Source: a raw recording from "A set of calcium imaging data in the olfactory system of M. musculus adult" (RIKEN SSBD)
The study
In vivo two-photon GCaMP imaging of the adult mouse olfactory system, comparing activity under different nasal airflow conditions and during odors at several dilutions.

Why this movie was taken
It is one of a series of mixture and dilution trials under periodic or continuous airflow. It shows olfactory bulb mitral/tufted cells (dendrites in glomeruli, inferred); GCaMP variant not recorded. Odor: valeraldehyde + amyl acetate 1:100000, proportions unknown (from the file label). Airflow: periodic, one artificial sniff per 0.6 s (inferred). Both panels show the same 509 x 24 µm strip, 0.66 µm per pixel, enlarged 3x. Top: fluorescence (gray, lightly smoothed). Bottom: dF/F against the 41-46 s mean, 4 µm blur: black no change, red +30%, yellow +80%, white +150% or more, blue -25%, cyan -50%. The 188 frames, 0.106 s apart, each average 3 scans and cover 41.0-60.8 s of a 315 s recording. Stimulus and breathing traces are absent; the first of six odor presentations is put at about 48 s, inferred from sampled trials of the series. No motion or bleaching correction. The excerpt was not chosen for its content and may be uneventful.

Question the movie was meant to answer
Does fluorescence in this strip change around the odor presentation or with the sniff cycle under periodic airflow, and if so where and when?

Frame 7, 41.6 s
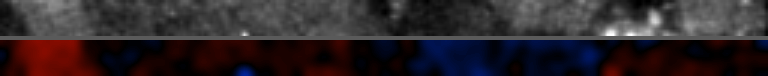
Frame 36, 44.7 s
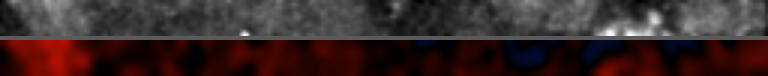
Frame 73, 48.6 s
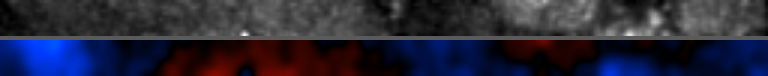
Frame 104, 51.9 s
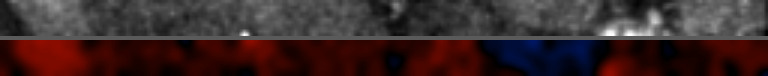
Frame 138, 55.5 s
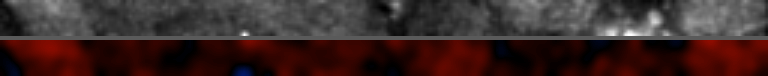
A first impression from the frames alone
Odor flattens the peaks of the airflow-paced glomerulus but spares its troughs, and recovery takes about four cycles. Frames and kymograph: this patch swings about ±15-19% every 0.6 s, but its peaks are almost absent near 48.9 and 49.5 s, weak near 50.0 s, intermediate near 50.7 s and full again by 51.3 s. The troughs near 48.6, 49.2 and 49.8 s stay deep. The neighbours' strong surges are mostly over after the second pulse, so the recovery seems to outlast them and is more graded than the two-cycle loss in the summary. Established: periglomerular, short-axon and granule circuits can carry inhibition between glomeruli. Inference: slowly decaying lateral or presynaptic inhibition, occlusion of the sensory neurons' mechanical response by an odorant, or a pressure change when the odor valve opens. Because troughs do not deepen during the surge, a reduced sniff-driven input fits better than added tonic inhibition.

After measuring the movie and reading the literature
Odor briefly weakens an airflow-driven spot's rhythm
In one recording, a patch of the mouse smell centre that brightens with every puff of air lost about a quarter to a third of its brightening for two puffs, while an odor strongly activated neighbouring patches, and then recovered.

This rests on one patch, one odor presentation and one movie, and the tests that would name its cause cannot be run: there is no blank trial, no airflow trace, and none of the other five presentations.

Under pulsed nasal airflow one end patch, probably a glomerulus, brightens with each artificial sniff so regularly that a fixed 0.599 s template explains 99% of the variance outside the odor period. When the odor arrives, mid-strip territories surge by more than 150% and this patch's brightening shrinks. Its gain above the trough is 0.76 and 0.64 in two successive cycles; none of 28 control cycles is as low. The third cycle, 0.87, is mainly a downward shift of the whole trace: with a free offset its rhythm is 0.96 of normal. The fourth is within or near noise. Every third of the patch shows the loss, and it ends at the border, where adjoining pixels brighten.

So the first reader saw a real event but overstated it. Two thirds to three quarters of the swing survives. Recovery does not outlast the neighbours: loss (-13.5, -18.0, -8.3, -2.3) and mid-strip surge (79, 73, 25, 5) fade together. The troughs dip by 4 to 8 points. Whether they could have fallen further is unclear: in continuous airflow the patch has a similar displayed brightness, but scaling between movies moves that value above or below the trough. The trough argument for reduced input is therefore undecided.

Averaging three scans and sampling 5.66 frames per cycle can distort single peaks, but not the template measurement, where controls share the same sampling. Removing the display gamma does not matter. Lateral shift and clipping are negligible; focus change is not excluded. Showing only the first presentation could make a chance event look typical, and three of the four preceding cycles were already slightly low.

The odor does not excite this patch in the two continuous-airflow movies, which cannot test the loss because the rhythm is absent. I favour inhibition from the activated neighbours. Suppression of the sensory neurons by the odorant would look the same, and a weaker air pulse remains possible: no other region loses rhythm, but each gains odor signal that could hide it.

The nearest paper opened, PMC11908152, already reports suppressed glomeruli beside excited ones, with suppression growing with excitation; inhalation-linked suppression is also known (PMC6597857). What is left is the cycle-by-cycle loss on an airflow-driven rhythm. The probable source paper could not be read and may plot it. I score this as a modest new case of a known kind.

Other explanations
1. Odorant suppression of the mechanically driven sensory neurons, about 0.3. For: follows the odor; receptor-level antagonism is established. Needs epithelial or axon-terminal imaging; cannot be run.
2. Weaker air pulse around valve opening, about 0.18. For: no airflow trace or blank; three of four pre-odor cycles slightly low. Against: no other region's rhythm is reduced in cycles 1-2 (free-offset slopes: L2 1.64, 1.52; bright structures 1.32, 1.41; R 1.86, 1.40), but each of these gains signal with the odor, which could hide a loss, and R is noisy (control SD 0.44).
3. Movement, focus, display or projection, about 0.07. Against: lateral shift 0.04 px against control SD 0.13; pixels at or below 5 are 0.06%; loss bounded by the patch while touching pixels rise; same without the gamma step. Focus change is not excluded.
4. Sampling at 5.66 frames per cycle. The phase-aware template removes this; 0 of 28 control cycles are as low as cycles 1-2.
5. Phase shift instead of gain loss: fitted delays 10-15 ms (control SD 5 ms), too small to explain the loss.

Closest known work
NEAREST: PMC11908152 (opened): mitral/tufted glomeruli in awake mice, excited and suppressed glomeruli in one field, more suppression with more excitation (r -0.67), attributed to inhibition within and between glomeruli. Same: suppression beside excitation. Left as new: the loss measured cycle by cycle on an airflow-driven rhythm, in one patch and one presentation.
PMC6597857 (opened): artificial inhalation with GCaMP; inhalation-linked suppression in 8 of 93 mitral and 5 of 240 superficial tufted cell-odor responses; detectability depends on baseline. Single cells, 0.25 Hz.
PMC7335155 (opened): widespread odor antagonism in sensory neurons; supports rival 1; odor pairs, not airflow.
PMC6367436 (opened): strong lateral inhibition from about 5% of stimulated spots, more variable in early-phase cells; the mechanism exists but is sparse.
PMC7378796, PMC13116878 (opened): airflow-locked activity; no odor loss of it in the passages read.
PMC12506969 (opened): odor and airflow behaviour, not this measurement. PMC4219419 (opened): my search words had no match.
Wu et al. 2017, PMC6596515: not available; could contain it.

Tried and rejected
Single-frame maxima were replaced by a phase-aware template because sampling drifts against the cycle. Rejected: pure phase shift, measurable lateral shift, clipping, loss at one edge only, gamma as the cause. Rejected as stated: recovery outlasting the neighbours. Withdrawn from my first draft: the claim that the troughs are at a floor, which does not survive scaling between movies, and a three-cycle loss of rhythm, since cycle 3 is mainly an offset. A lag analysis did not order the events. The far-left edge is too noisy to use. Two scripts failed on syntax, one search was refused, two papers were unavailable.

